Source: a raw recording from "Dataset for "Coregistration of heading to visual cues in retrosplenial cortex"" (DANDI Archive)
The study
The authors ask how posterior dysgranular retrosplenial cortex aligns the sense of heading with visual landmarks. Awake mice are head-fixed under a two-photon microscope in a round, air-floated chamber with visual cues on its wall; heading relative to the wall changes by motor, by the mouse's paws, or by turning the mouse.

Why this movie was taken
It is one of many raw recordings, not chosen for what it shows. Here a motor turns only the wall; the female mouse (SKKS127) stands on a still false floor. This is the first rotation block, lit according to the protocol. Excitatory neurons express GCaMP6s (Slc17a7-Cre transgenic), brighter when calcium rises with firing. One greyscale fluorescence panel, 1.36 µm per pixel (about 650 µm across). 150 frames, 0-59.6 s, about 0.4 s apart, each averaging 4 raw frames; timing assumes 10 raw frames/s as in the paper (the file states about 20). Heading starts at 262° and increases; full turns end at 19.7, 39.1 and 59.2 s. Cue positions are not recorded. Sideways motion was corrected, but focus shifts remain; contrast is fixed, with light smoothing. Only the first 600 of 15,050 raw frames are shown.

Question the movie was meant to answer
Does the activity of individual neurons vary with heading relative to the wall, and does any such pattern repeat across turns?

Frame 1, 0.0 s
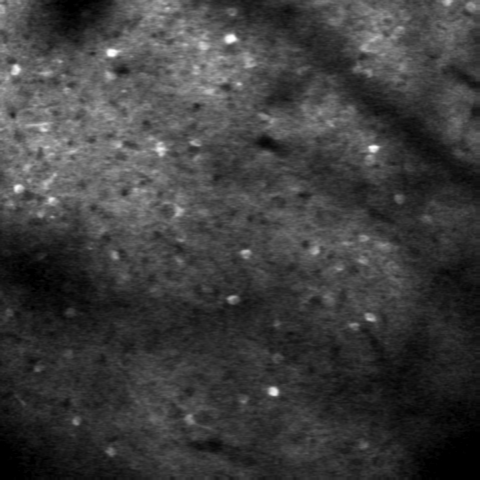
Posterior dysgranular retrosplenial cortex receives visual input and exchanges signals with the brain's head-direction network, which places it well to tie an animal's sense of heading to landmarks. Here excitatory neurons carry GCaMP6s, so a soma brightens when a burst of spikes lets calcium in, then fades over a second or more. At roughly 18° per second, that decay would smear a cell's response over tens of degrees. Because only the wall turns while the mouse stands still, the vestibular organs should report no matching rotation. A neuron that fires at the same wall angle on each turn would therefore most likely be following the visual scene, although arousal or paw movements could also drive firing.

At 262°, a sparse set of somata stands out from a diffuse glow of labelled dendrites and axons, and a few short processes lie in the plane. Many small dark profiles among them are probably unlabelled or quiet cell bodies and nuclei, or small vessels cut across. The broad dark bands are probably shadows of overlying blood vessels, which dim the neurons beneath. One frame cannot separate a firing cell from one with high resting calcium or strong expression, so heading tuning is still untested.

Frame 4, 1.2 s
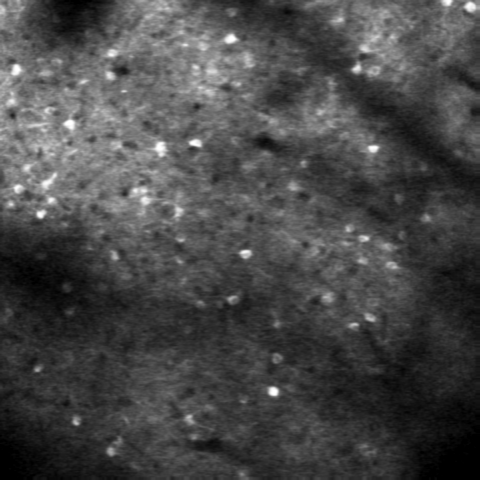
A new set of excitatory neurons becomes active as the wall turns about 14°, while some that were bright at the start fall quiet. In the densely labelled region, a cluster of somata and one cell with a short attached process brighten by 0.4 s. Another soma, barely distinguishable at first, is bright by 0.8 s, and one beside the shadowed region climbs between 0.4 and 1.2 s. These staggered rises fit spike bursts loading GCaMP6s with calcium within a few hundred milliseconds. Meanwhile, a bright soma next to a dark profile fades, as do several cells farther away, probably clearing calcium after earlier firing.

Rises and falls among close neighbours, while the dark profiles mostly hold their places, make a focus shift an unlikely sole cause. The increases outnumber the decreases, though, and the surrounding neuropil brightens by nearly a fifth, almost all of it by 0.4 s. A shared response to motion onset or arousal could therefore be mixed with visual drive, and only later turns can separate these.

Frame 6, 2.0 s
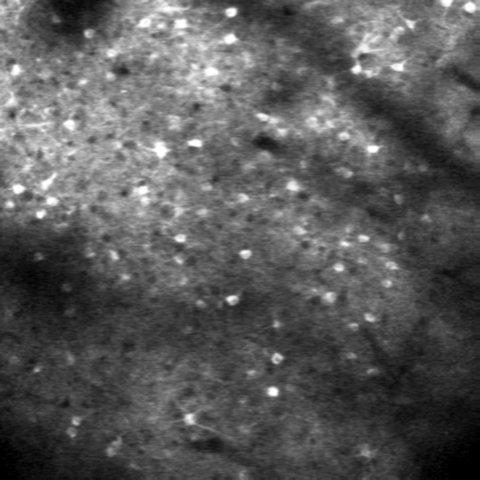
A large share of the excitatory population now fires nearly together while the wall turns only about 15°, to roughly 291°. The neuropil and a few somata brighten by 1.6 s, the neuropil by about 17%, then dozens of somata across the field rise within the next 0.4 s. Calcium signal also fills processes: dendrites stand out around the dark profile beside the large vessel shadow, and a neuron in the sparser region shows its soma with a long, thin branch. The neuropil rise suggests many dendrites and axons are active as well.

Such broad synchrony is more than neurons tuned to scattered headings should produce, so it strengthens the case for a shared drive, probably arousal, a paw movement or a salient visual cue. Most dark profiles and persistent somata hold their places, while a few cells dim, including one beside a dark profile. A movement-linked focus shift could still have exposed some of the cells and branches, and fine detail does soften briefly at 1.6 s as the burst begins.

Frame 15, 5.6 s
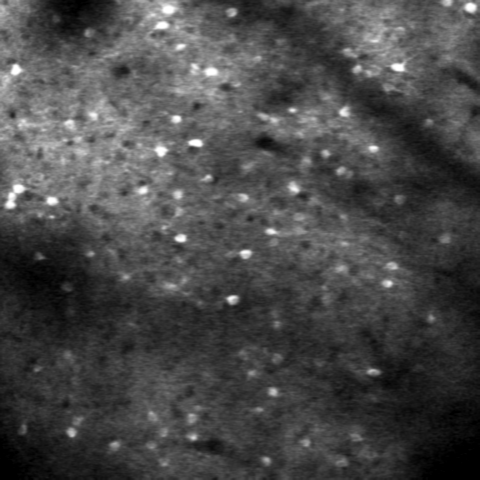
The shared burst comes in two waves before it subsides, while a different subset of excitatory neurons becomes active, as the wall turns about 70°, to roughly 0°. The neuropil dips only slightly by 2.8 s, swells to a second peak at 4.0-4.4 s, near 333-341°, and falls mainly after 4.8 s. About as many somata gain signal as lose it over the interval. In the densely labelled region, an elongated cell with a process is almost gone by 3.2 s, a decline that fits GCaMP6s and calcium clearance once firing stops.

Other neurons rise, mostly between 3.2 and 4.4 s: a soma above the persistently bright pair in that region, one beside the large vessel shadow, and a soma crowding its neighbours next to the other shadow. Such turnover could reflect heading-dependent visual drive, but these rises coincide with the second wave, so a shared drive may recruit them too, and one pass cannot show tuning. Several somata stay bright, so they probably fire repeatedly or have high baseline fluorescence.

In the sparser region, faint somata appear while the branched cell loses its visible process. A small focus shift may contribute there, although most larger dark profiles hold their places.

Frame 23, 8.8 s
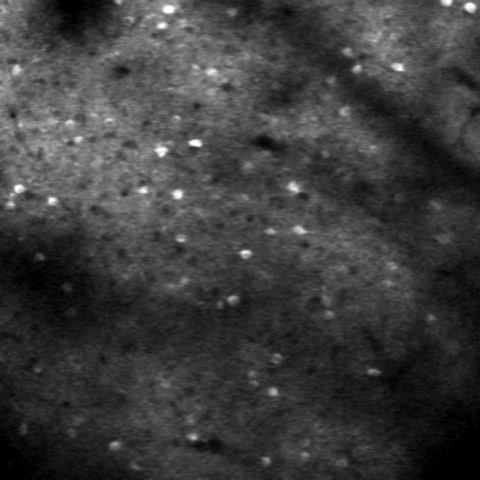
Another, weaker wave of shared activity passes through the excitatory population near 33-43°, then the network quiets as the wall slows to about 6° per second and reaches roughly 47°. At 7.2 s the neuropil brightens in the densely labelled region, a nearly invisible soma lights up, and a thin process beside a neighbouring soma becomes clear; all three fade by 8.8 s. That short time course suits a brief spike burst and GCaMP6s decay. A rise so soon after the earlier waves points to recurring arousal or movement as much as to vision, although slower image motion could help explain the lull.

Individual neurons also follow their own timing. The soma above the persistently bright pair, recruited before 5.6 s, is nearly gone. A neuron below that pair brightens by 7.2 s and stays bright, while another with a short process near the centre rises only by 8.4 s. These are candidates to check at the same angles next turn. Slightly altered dark profiles in the sparser region suggest that focus contributes there.

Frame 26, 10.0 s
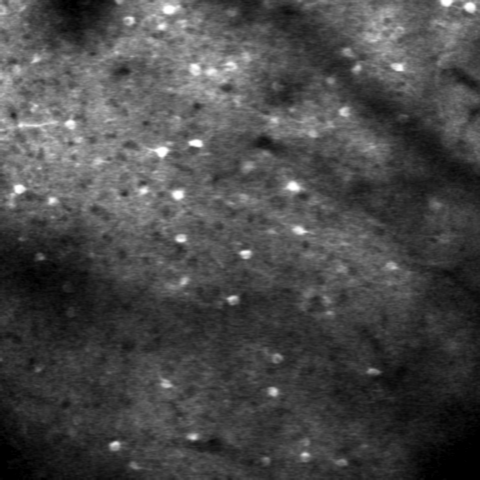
Another group of excitatory neurons becomes active as the wall regains speed and turns about 24°, to roughly 71°, while others fall quiet. In the densely labelled region, a long process is faint at 9.2 s and clear by 9.6 s, and the soma in line with it brightens most by 10.0 s. If they belong to one cell, this is probably a dendrite carrying spike-driven calcium, which can rise faster in a thin process than in a soma.

Two neurons flanking a persistently active soma rise together by 9.6 s and strengthen by 10.0 s, possibly through shared input. Meanwhile, the neighbour of the processed neuron near the centre fades by 9.2 s, although that neuron stays bright.

The neuropil also brightens, so a mild shared drive, or a response to the faster image motion, may again accompany cell-specific activity. Subtly altered dark profiles leave room for a focus shift, particularly for the newly visible process; turn two must test angle dependence.

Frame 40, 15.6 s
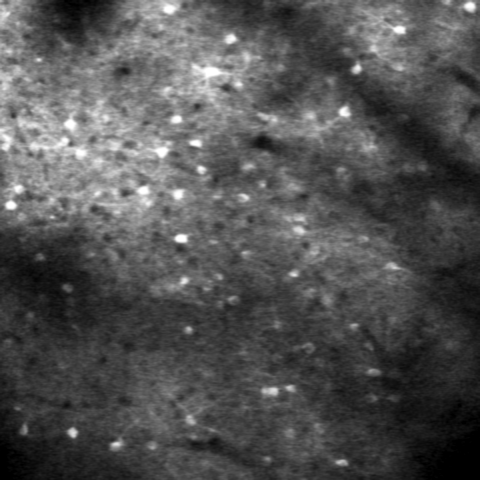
The excitatory population turns over gradually, passes through a mild shared rise, then joins another broad burst as the wall moves about 109°, to roughly 180°. Between 12 and 14.4 s, as the wall passes from about 106 to 155°, a bright neuron below the small dark vessel-like profile near the centre and another farther below dim away. They do so while the neuropil swells to a peak at 12.8 s, so their silence is not a population-wide lull. A neuron beside the persistently active soma in the densely labelled region strengthens by 13.6 s, and one in the sparser region climbs from 12.0 s. These offset time courses again make candidates for heading-dependent firing.

Between 14.8 and 15.6 s, the neuropil and many somata brighten together, and dendrites radiate visibly from a neuron in the upper field. This resembles the burst at 2.0 s but comes some 110° away in wall angle, so arousal or movement remains a likely shared drive. The tissue blurs at 15.2 s and is sharper by 15.6 s, as expected if the brain shifted in depth while the mouse moved, and this may have exposed some branches.

The soma in line with the long process recovers by 14.8 s while the process is only faint, which weakens my suggestion that they belong to one cell.

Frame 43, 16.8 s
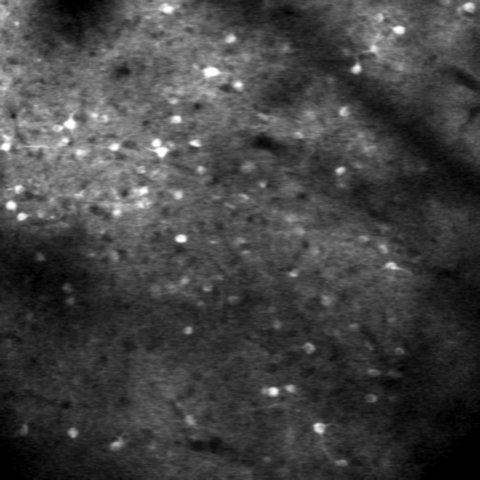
The broad burst ends, and a smaller set of excitatory neurons takes over as the wall turns about 23°, to roughly 203°. Neuropil is still bright at 16.0 s but dimmer by 16.8 s, and the upper-field neuron loses its visible dendrites while its soma stays bright. Thin dendrites can clear calcium faster than a soma, though a focus shift could also hide them.

Against this decline, a soma touching a persistently active one appears by 16.4 s, as does a neuron at the edge of the lower shadow, faint at 16.0 s. In the sparser region, a neuron with a long process rises from 16.0 s and stays bright. Rises during a population decline suggest cell-specific input, so these neurons are candidates for testing near 200° on turn two.

A long process also shows in the dense region at 16.4 s, but it lies nearly 30 µm from the one seen at 10.0 s and lines up with different somata. It therefore probably belongs to another neuron, and the earlier soma stays bright without its aligned process becoming clear.

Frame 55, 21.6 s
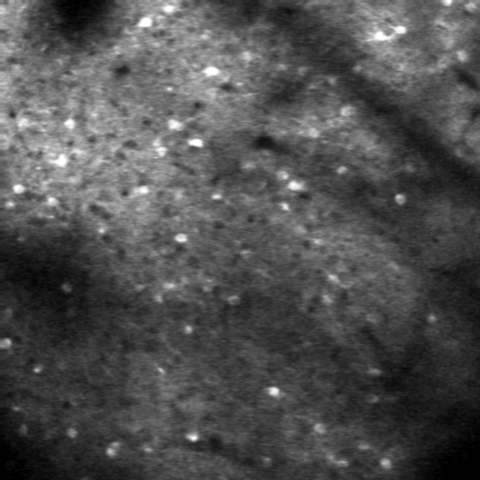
The first turn ends at 19.7 s, and by 21.6 s the wall is near 305°, just past the angle of the first broad burst. The neuropil, at a low at 17.6 s, swells through 18.8-20.0 s, dips, and rises again by about a fifth at 21.6 s, when several central somata that were faint or absent at 20.0 s join. This second-pass response looks weaker, without dozens of cells joining, which suggests that any visual drive near this angle was amplified on turn one, probably by arousal or motion onset.

Before that, activity turned over. Across the large vessel shadow, a neuron with dendrites becomes prominent by 18.4 s; in the dense region, another with short processes does so by 19.2 s, and both stay bright. The sparse-region neuron recruited near 200° dims gradually, so its first-turn response was transient.

One member of the persistently bright pair fades gradually from about 19 s while the other stays bright, so neighbours with similar long-lasting signals can still part company. Fine detail softens from 21.2 s, however, so a focus shift probably contributes to these exchanges, and matched angles do not guarantee that matched cells are in view.

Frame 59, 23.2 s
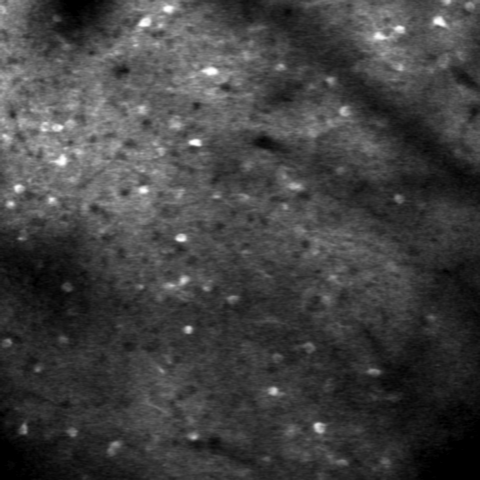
The second-pass response subsides as the wall turns about 33°, to roughly 338°, and a smaller group of excitatory neurons takes over. The central somata near the small dark profile dim step by step along with the neuropil, as do two neurons in the dense region, which fits GCaMP6s decay after firing slows. On turn one the population was in its second wave at these angles, so this decline does not repeat it, and a shared state unrelated to the wall is the simpler explanation.

Other cells rise at different times: a soma beside an active neighbour in the lower centre by 22.0 s, then a neuron across the large vessel shadow, visible at 22.4 s and strongest by 22.8 s with a short process. An adjacent pair in the dense region sharpens abruptly at 22.8 s, their rims brighter than their centres because GCaMP6s is largely excluded from nuclei. The tissue shifts briefly around 22.4-22.8 s, so refocusing may have exposed that pair, and they are weaker candidates for heading tuning.

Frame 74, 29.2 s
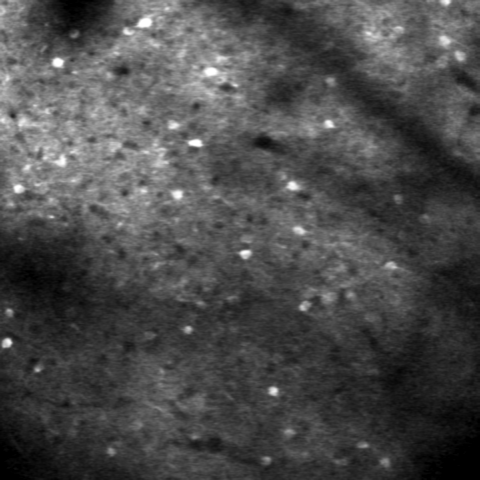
Activity passes to another set of excitatory neurons as the wall turns about 92°, to roughly 70°, slowing to about 6° per second near 50° on the way. In the dense region, a soma that was barely visible turns bright by 24.0 s and stays so, suggesting repeated firing. A central soma follows by 25.2 s, as do cells around a dark profile nearer the sparse region. A neuron with a short process climbs to a peak near 27.2 s. Meanwhile the bright soma below the dense region and a large one in the lower field fade by 26.4 s, fitting GCaMP6s decay after firing slows.

The neuropil brightens between 0 and 11°, where it was dimming on turn one, and dims by 28.0 s. That mismatch favours arousal or movement for the first rise. It brightens again by 29.2 s with several new somata, at almost the angle of the mild rise at 10.0 s on turn one. Both rises follow the wall regaining speed, so angle, image speed or chance could explain the match. The rimmed pair disappears by 26.4 s, and focus may contribute to this and to losses in the sparse region.

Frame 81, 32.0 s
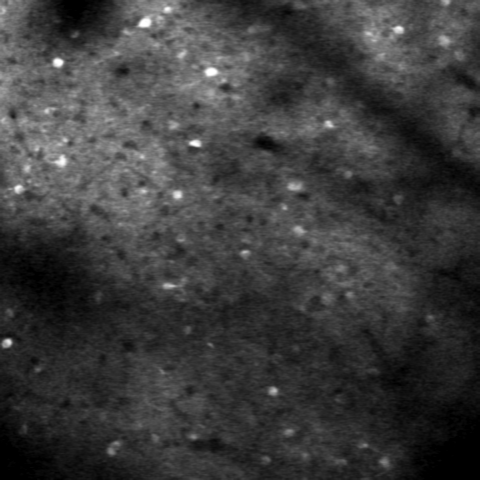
The excitatory population quiets, then passes through a sharp, brief shared burst as the wall turns about 46°, to roughly 116°. Neuropil dims by 30.0 s, jumps by about a third with many somata at 30.8 s near 99°, and is back down by 31.6 s. Turn one brought no such burst at that angle, so arousal or movement remains a likely driver.

Against this background, cells exchange activity. By 31.2 s an elongated neuron at the edge of the lower shadow lights up with a process-like extension, as does a soma across the large vessel shadow; both remain visible at 32.0 s, suggesting recent spike bursts. The two central neurons below the small dark profile that went quiet between 106 and 155° on turn one dim again from 31.2 s, near 105°. They sit at the same positions, so this is one of the better two-turn repeats, although both also dim with the neuropil this time.

Dark profiles change outline around 30.4 s, and one becomes clearer where a clustered soma vanished in the sparser region, so focus probably explains part of this turnover. Several somata stay bright throughout, consistent with repeated firing or high baseline.

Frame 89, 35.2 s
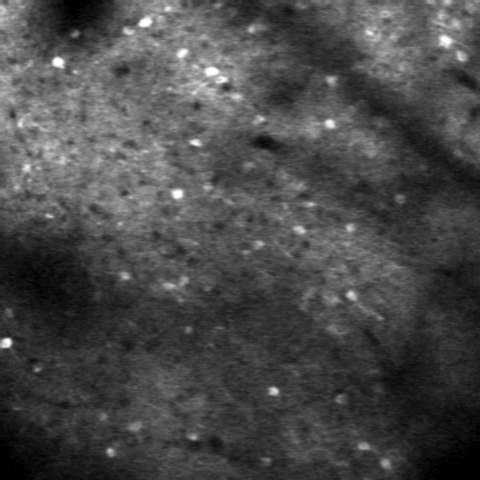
A broad burst begins to recruit the excitatory population again as the wall turns about 64°, to roughly 180°, the same angle as the burst at 15.6 s. After a small bump at 32.8 s the neuropil is low until 34.0 s, then brightens with many somata to 35.2 s, and fine processes become visible beside the active upper-field soma. The population rise is the closest repeat so far, so visual drive near this angle deserves more weight than I gave it at 15.6 s. Arousal recurring by chance or with each turn remains possible.

The cells taking part are not the same throughout. In the sparser region, a neuron with a long process is clear by 34.0 s, but it lies nearly 70 µm from the processed neuron recruited near 200° on turn one, which stays dim. Timing also differs between cells: a soma beside the large vessel shadow dims by 33.2 s, then is strongest at 35.2 s, while a bright dense-region soma fades by 34.8 s. Some dark profiles soften or disappear, so focus may have exposed some of these cells and processes.

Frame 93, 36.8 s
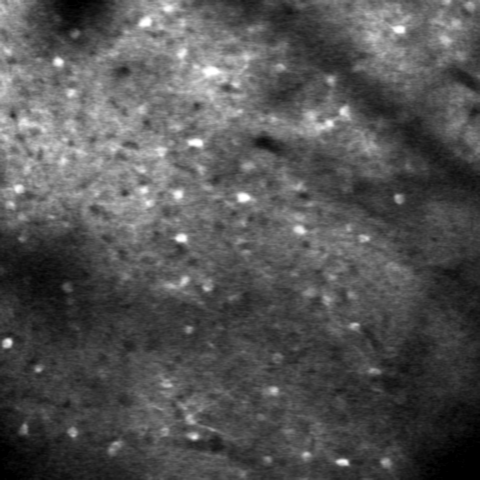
The shared burst grows and its membership changes as the wall turns about 36°, to roughly 216°. Neuropil holds up, then brightens further with many cells at 36.8 s, whereas it was near its minimum at 203-220° on turn one. The repeated burst is therefore only partly locked to angle, and arousal or movement could set its duration.

Individual neurons switch on in sequence. A central soma, faint at 35.6 s, is bright by 36.0 s; one below it follows by 36.4 s; another across the large vessel shadow climbs through 36.8 s. Their staggered, sustained rises fit separate spike bursts. Meanwhile the sparse-region neuron with a long process fades from 36.0 s.

Fine detail stays soft from 35.2 s, and at 36.8 s a cluster beside the vessel shadow and a branched neuron in the lower field appear within one frame. That branched neuron and both central somata occupy positions last bright on turn one, the branched cell near 2.0 s. The brain probably shifted in depth toward the plane imaged then, so some of these neurons may be returning to view and not only to firing.

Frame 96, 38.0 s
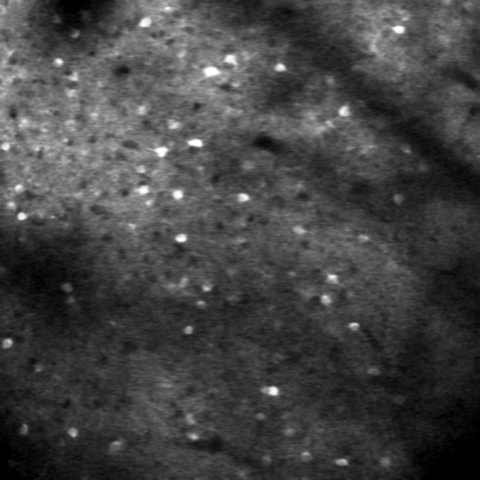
The broad burst peaks at 37.2 s and then ends, and excitatory activity narrows to a distinct set of neurons as the wall turns about 26°, to roughly 242°. Neuropil dims from 37.6 s, while the cluster beside the large vessel shadow and the branched lower-field neuron fade, so much of the population has probably stopped firing.

Other neurons rise against that decline. By 37.2 s a soma appears beside the persistently active one in the upper field, and another lights up near the large vessel shadow; both remain bright. In the dense region, the pair member that faded after turn one strengthens through 37.6 s with short processes at its soma, probably proximal dendrites. It is not the processed cell prominent near 253° on turn one, which lies elsewhere in that region and is dim now. A central soma follows by 37.6 s, and another nearer the sparse region by 38.0 s.

Opposing changes would argue for cell-specific input, but somata bright since 24 s, including one high in the dense region, dim while cells last seen on turn one are visible. A shift in imaging depth is therefore probably behind part of this exchange, including the abrupt appearances and the lost branches.

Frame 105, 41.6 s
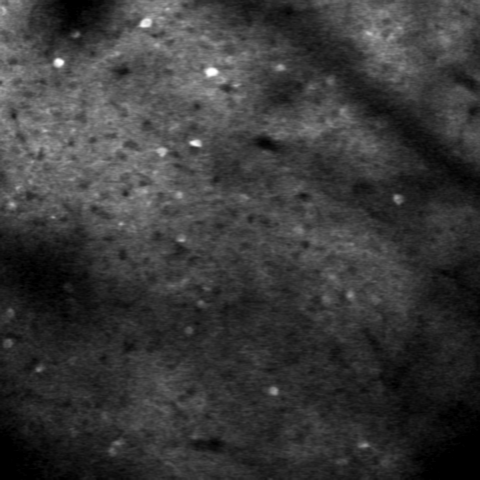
The excitatory population falls quiet as the second turn ends at 39.1 s and the wall reaches about 320°. Most somata dim progressively over three seconds, many of them losing most of their signal while hardly any gain, as expected if firing stops and calcium clears. The neuropil is left comparatively even. The wall passes 290-305° without the broad burst seen there on turn one and only weakly echoed on turn two. Visual input at this angle is therefore not enough to produce it, which strengthens the case for motion onset or arousal.

A few neurons oppose the decline. One in the upper dense region strengthens by 40.0 s and stays bright, as does one beyond the large vessel shadow's edge. The first was bright for many seconds before the burst and dipped only around 38 s, so the imaging plane settling back may explain its return. A lower-field neuron appears by 39.2 s, its long process clearest at 40.0 s and fading before the soma, suggesting a brief spike burst. The dense-region neuron with short processes declines from about 39 s. It was bright almost throughout turn one, so it does not single out one heading.

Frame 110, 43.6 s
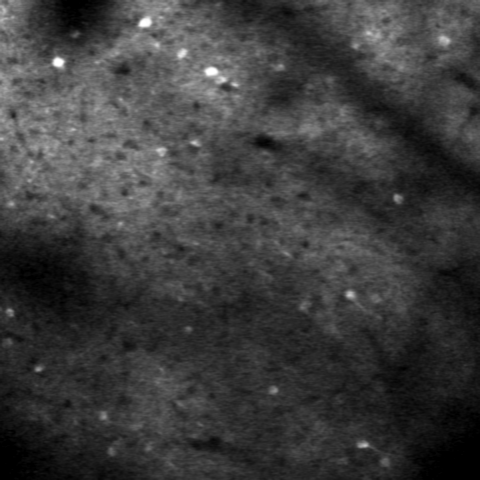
Population activity stays low, but a small set of excitatory neurons becomes active as the wall turns about 27°, to roughly 347°. Beside the persistently active soma in the upper dense region, a neuron with a bright rim appears by 42.0 s, and a smaller one next to the adjacent dark profile strengthens by 42.4 s. A soma across the large vessel shadow also emerges by 42.4 s, near 333°. None of these is at the position of the rimmed pair or the cross-shadow cell seen near 322-338° on turn two, and those earlier cells stay dim. Matched angles therefore bring different neurons into view here, which speaks against a stable heading response in either set, unless the imaging plane has moved.

A sparse-region neuron and one in the lower field regain visible processes by 42.0-42.4 s, fitting renewed spiking, though refocusing could expose them. The sparse-region cell was last active near 150-190°, so its firing is not confined to one heading. A bright central-upper soma fades stepwise throughout, and two fainter somata below it are lost, probably clearing calcium.

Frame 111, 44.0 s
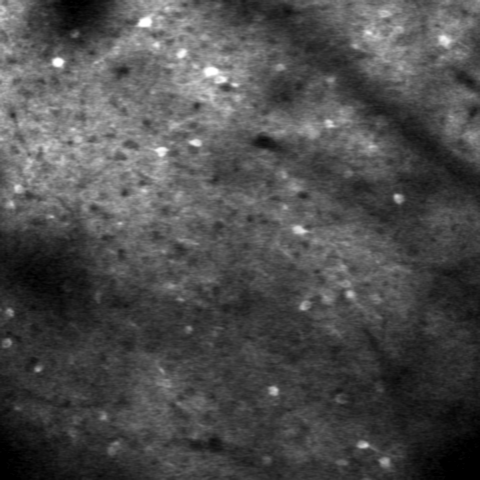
The quiet spell gives way to a shared rise across the excitatory population within 0.4 s, as the wall turns only about 8° to roughly 355°. Neuropil brightens by about a third over much of the field, and two dense-region somata, already modestly active, strengthen together. A soma below the small dark vessel-like profile goes from indistinguishable to among the brightest in the centre, and another lights up nearer the large vessel shadow. Such speed suits near-synchronous spike bursts, with GCaMP6s loading faster than it clears.

Neuropil also rose between 0 and 11° on turn two but was dimming here on turn one, so visual drive is possible, yet arousal or movement explains a sudden, widespread onset at least as well. Fine detail softens in the same instant, as it does when several other bouts begin, which would fit the brain shifting as the mouse moves.

The sparse-region neuron does not join: its soma holds steady while its process becomes harder to see. Larger dark profiles hold while finer ones change, so refocusing may have exposed some abrupt arrivals.

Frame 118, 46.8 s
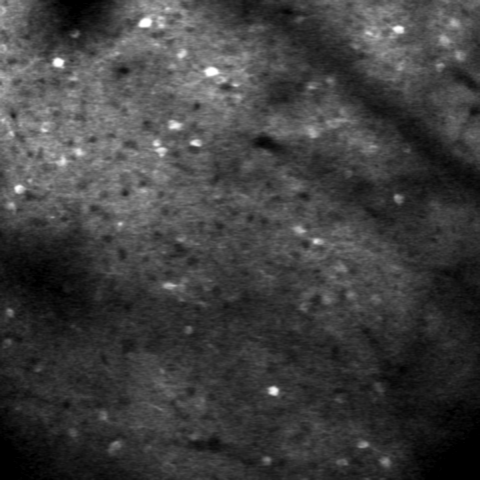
The shared rise fades, and a second, more local group of excitatory neurons takes over in the dense region as the wall turns about 50°, to roughly 45°. Neuropil stays bright at 44.4 s, dims by 45.6 s, then peaks again at 46.0 s before falling, so these are probably two brief bouts rather than one long burst. The second falls near 32-40°, close to the weaker wave near 33-43° on turn one, though recurring arousal could also space bouts this way.

Individual cells join at different times. A soma above the dense-region pair appears by 44.4 s and strengthens through 46.0 s. It is a close neighbour, about 10 µm away, of the cell active above that pair near 340-0° on turn one, not the same cell. It was also active at 5-50° on turn two, so it is a two-turn candidate, though it was weak at those angles on turn one. Several somata left of that pair, and one beside the bright central soma, rise by 46.0 s; a soma touching one of the pair follows by 46.4 s. Meanwhile several sparse-region cells fade, consistent with calcium clearance. Somata and processes alter together around 45.6 s, so focus may sharpen the apparent separation between bouts.

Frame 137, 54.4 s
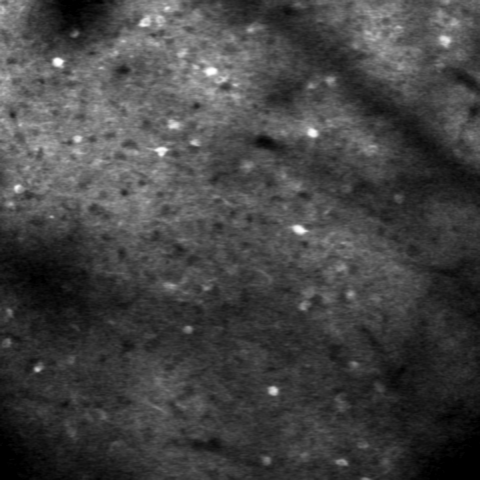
The excitatory population has one more shared bout near 58-76°, quiets, then rebuilds selectively as the wall turns about 136°, to roughly 181°. At 48.0 s the neuropil brightens with a soma low in the dense region; the neuropil peaks at 48.8 s, near 76°, and is falling by 49.2 s. Mild rises came near 70-80° on both earlier turns, each time soon after the wall had slowed near 50° and sped up again. Angle, image speed or chance among frequent bouts could explain this. The individual cells do not repeat: central and lower dense-region neurons that were bright near 70° on both earlier turns are dim.

Many somata dim by 50.4 s, including a persistently bright lower-field cell, so a focus shift may deepen the lull. Neurons then diverge. One central soma returns strongly by 52.0 s, with a brief neuropil rise, and stays bright while its neighbour remains dim; beyond the large vessel shadow, one neuron fades as another takes over by 50.4 s.

At 54.4 s a member of the dense-region pair, faint at 53.2 s, fires again with short processes, and a soma near the large vessel shadow rises with it. Neuropil brightens only slightly at 172-181°, where both earlier turns began their broad bursts, so that repeat is still unsettled.

